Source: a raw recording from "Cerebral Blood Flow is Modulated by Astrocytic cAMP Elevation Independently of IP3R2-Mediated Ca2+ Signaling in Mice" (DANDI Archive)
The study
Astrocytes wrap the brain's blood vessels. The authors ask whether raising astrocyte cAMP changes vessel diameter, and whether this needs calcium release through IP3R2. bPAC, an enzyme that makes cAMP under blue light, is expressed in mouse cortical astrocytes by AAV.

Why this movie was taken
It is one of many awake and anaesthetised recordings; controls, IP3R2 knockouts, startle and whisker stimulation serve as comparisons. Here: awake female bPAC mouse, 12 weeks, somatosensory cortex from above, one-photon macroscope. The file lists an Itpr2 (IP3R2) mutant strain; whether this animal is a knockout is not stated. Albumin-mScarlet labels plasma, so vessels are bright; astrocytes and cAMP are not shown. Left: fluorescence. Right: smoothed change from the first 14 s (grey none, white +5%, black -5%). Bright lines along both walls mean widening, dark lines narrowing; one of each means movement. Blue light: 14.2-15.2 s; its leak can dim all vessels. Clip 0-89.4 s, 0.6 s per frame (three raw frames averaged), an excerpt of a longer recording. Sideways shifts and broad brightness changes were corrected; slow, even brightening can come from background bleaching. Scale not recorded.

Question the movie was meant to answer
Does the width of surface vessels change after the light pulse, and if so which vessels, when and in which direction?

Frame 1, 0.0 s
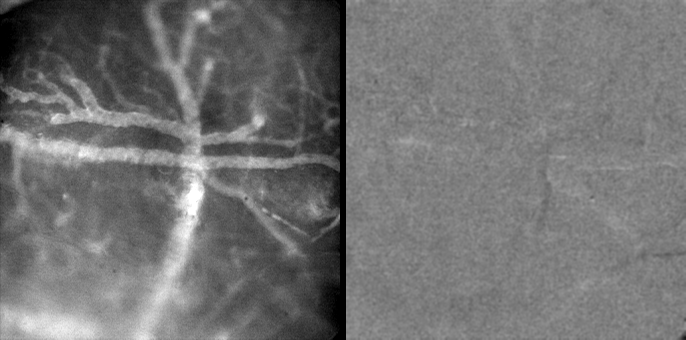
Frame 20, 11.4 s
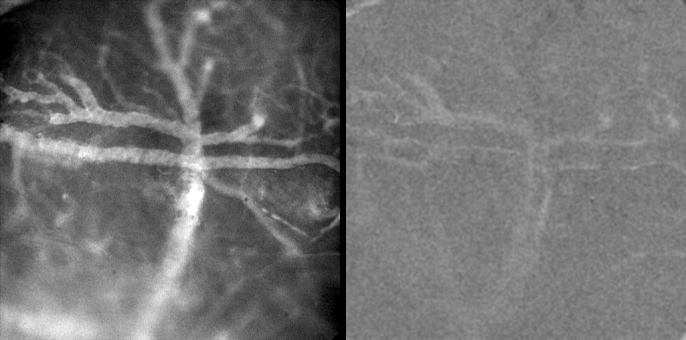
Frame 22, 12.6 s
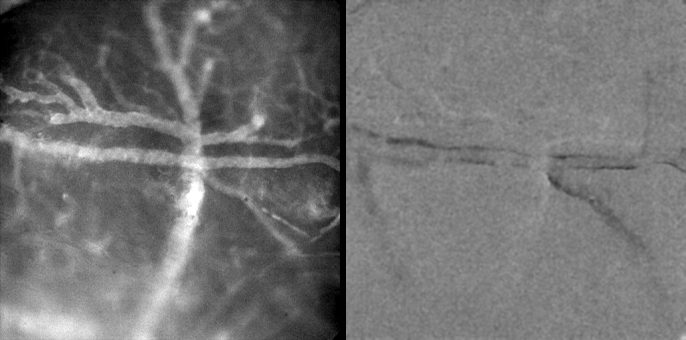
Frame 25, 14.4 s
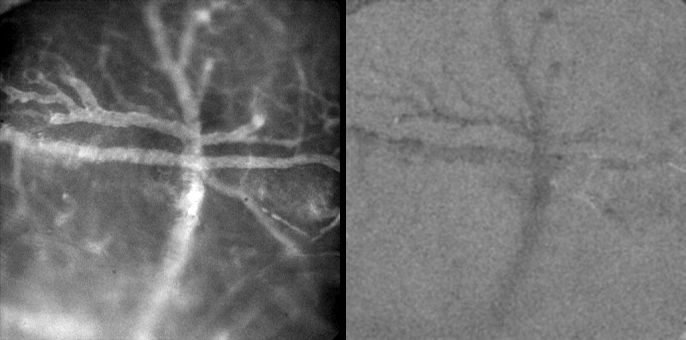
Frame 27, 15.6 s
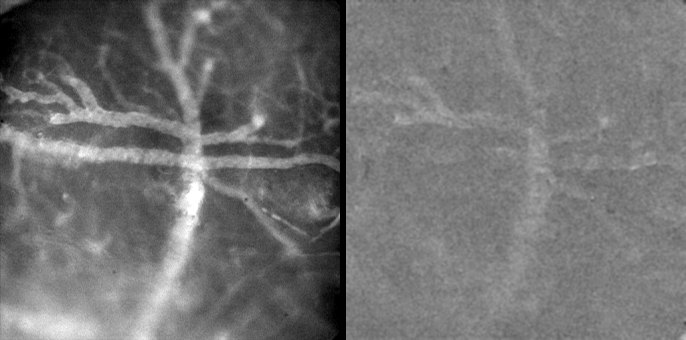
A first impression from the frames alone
The same microvessel segment loses its plasma signal repeatedly, including at the first frame, and refills as the arteries relax. Seen: the segment is already a sharp dark line at 0.0 s, in the same place as at 22.8 s and 78.6 s. The notes count only the 21-25 s and 76.8-80 s events, so this adds a third. A blurred dark patch beside the branch end appears at 2.4 s and in the same spot at 20.4 s, possibly a deeper continuation of the path. By the notes' timing, the later clearings (about 24-25 s and 79-80 s) coincide with arterial widening at 25 s and 78.6-79.2 s, and arteries were also wider near 1 s. Known: red cells exclude albumin dye, so packed or stalled cells look dark, and some capillary segments stall repeatedly. Inference: this may be a stall-prone segment that holds a column of red cells when inflow is low and is flushed when the feeding artery relaxes. Most constrictions do not trigger it, so a passing blood cell or white cell may also be needed.

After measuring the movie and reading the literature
A thin brain vessel briefly loses its glow
In an awake mouse, one fine brain vessel fully lost its plasma glow twice, for about two seconds each, with a third partial loss ending as the clip starts; a dense packet of red blood cells passing through is the likeliest but untested cause, and refilling was not reliably tied to widening arteries.

The decisive tests cannot be run here: blood cells are not labelled, three raw frames are averaged, and only 450 of 1600 frames are available. So the event is established, but its cause is not.

One fine vessel in this awake mouse fully loses its bright plasma line twice, at about 20-24 s and 76-80 s. In the first frame it is still partly dark, the tail of a third event. The right arm normally stands 14 grey levels above background (sd 2). It is at 2 in frame 1, -2 in the first full event and -7 in the second. Image shifts are under 0.1 pixel and sharpness does not change with the events. The patch at 2.4 s lies on the same path but is a weak dip.

The vessel is not simply the oblique branch continued: its dark path has a second arm, and the branch's lumen does not darken with it. In one-photon projection, overlapping vessels cannot be excluded. The dark interval also moves. In both full events the far right darkens 0.5-0.8 s after the left and refills 1.2-1.5 s after it. The refill delay is about two frames; the onset delay is about one or less.

A passing packet of dense red cells best fits this. In the second event three of five pieces become darker than background, as absorbing cells could make them. Against it, no piece is clearly below background in the first event, two are not in the second, and a similar vessel in a control movie never gets there. Collapse of the vessel therefore remains possible. A stationary stall is not shown.

The arterial link is mixed. Both full events begin as arteries narrow (p 0.02, for a statistic chosen after looking), and brightness weakly follows arterial width in three of five pieces. But only two of 21 narrowings gave a full event, the deepest gave only a weak dip, and clearing does not coincide with widening more than chance (p 0.37). Two full events are too few to settle it.

Clear reversible losses appear in two of five other movies, one a control (380) and one with the same subject id (358), so the light-driven enzyme is not required.

The source paper could not be opened; its record does not mention this. Brief stalls recurring in a subset of capillaries, and fewer stalls around arterial dilations, are already published (PMC10495839; also PMC12340613). What is left is one vessel in which the dark interval travels. The useful next step is a kymograph of the full unaveraged recording, then line scans with labelled red and white cells.

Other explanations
1. Stall at low arterial inflow, flushed as arteries relax (the reader's version), about 20%. For: both onsets fall while arteries narrow (slope percentiles 0.09, 0.17; circular-shift p 0.020, statistic chosen after seeing the data); weak brightness-artery correlation outside events in 3 of 5 pieces (r 0.27-0.49, p<=0.007), not significant in the 2 right-arm pieces (r 0.18, 0.02). Against: mean arterial slope at clearing is ordinary (p 0.37). In event 1 most of the vessel clears with narrow arteries (percentiles 0.27-0.45) and only the right end during widening; event 2 clears at above-median width (0.63-0.79) with slope changing sign. 21 troughs gave 2 full events, and the deepest (-1.31 at 53.4 s) only a weak dip.
2. A passing or lodged white cell leading a red-cell train, about 20%, overlapping the best explanation; needs a white-cell label.
3. Lumen collapse or constriction, about 18%. Fits the near-zero floor of event 1; fits event 2's below-background pieces poorly. Needs diameter measurement.
4. Focus, motion or processing artefact, about 3%.

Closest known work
PMC10495839 (opened), nearest. Same: brief stalls, most under 8 s, recurring in a subset of cortical capillaries; stall prevalence falls around large arterial dilations (65 dilations, 9 regions), with the same flushing idea. Differs: stationary red-cell shadows in many capillaries; here one vessel with a moving dark interval.
PMC12340613 (opened): stalls in awake mice, recurring in the same capillaries, with oxygen loss. Differs: point oxygen measurement.
Abstract openings only: PMC7571285 and PMC4552763, red-cell/plasma separation in vitro and in simulation; PMC8962364, pericyte loss raises stalling through leukocytes.
Left as new: only the left-to-right passage of the dark interval in one vessel, seen by one-photon imaging; I did not search exhaustively for that.

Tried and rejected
Image shift (at most 0.04-0.1 px) and focus: no event-specific change. Oblique branch as the source: no matching darkening. Depth of arterial narrowing as the trigger. Clearing tied to arterial widening: p 0.37. Full-record artery correlation: significant in 2 of 5 pieces, no consistent right-arm lag. Frame-1 timing: not measurable. Automated screen: found event 2 only here, so not used for negatives.
Raw-data handling: averaging three frames (0.6 s) blurs cells and limits onset delays; resizing limits width; the excerpt cuts the first event and hides any outside 450 of 1600 raw frames. Broad brightness division could not make a dark line a few pixels wide, and the loss is in the fluorescence panel, not only the baseline-relative change panel. One-photon projection mixes depths, so the arms could be overlapping vessels, and background light could alter apparent contrast. The unaveraged full recording was not available.

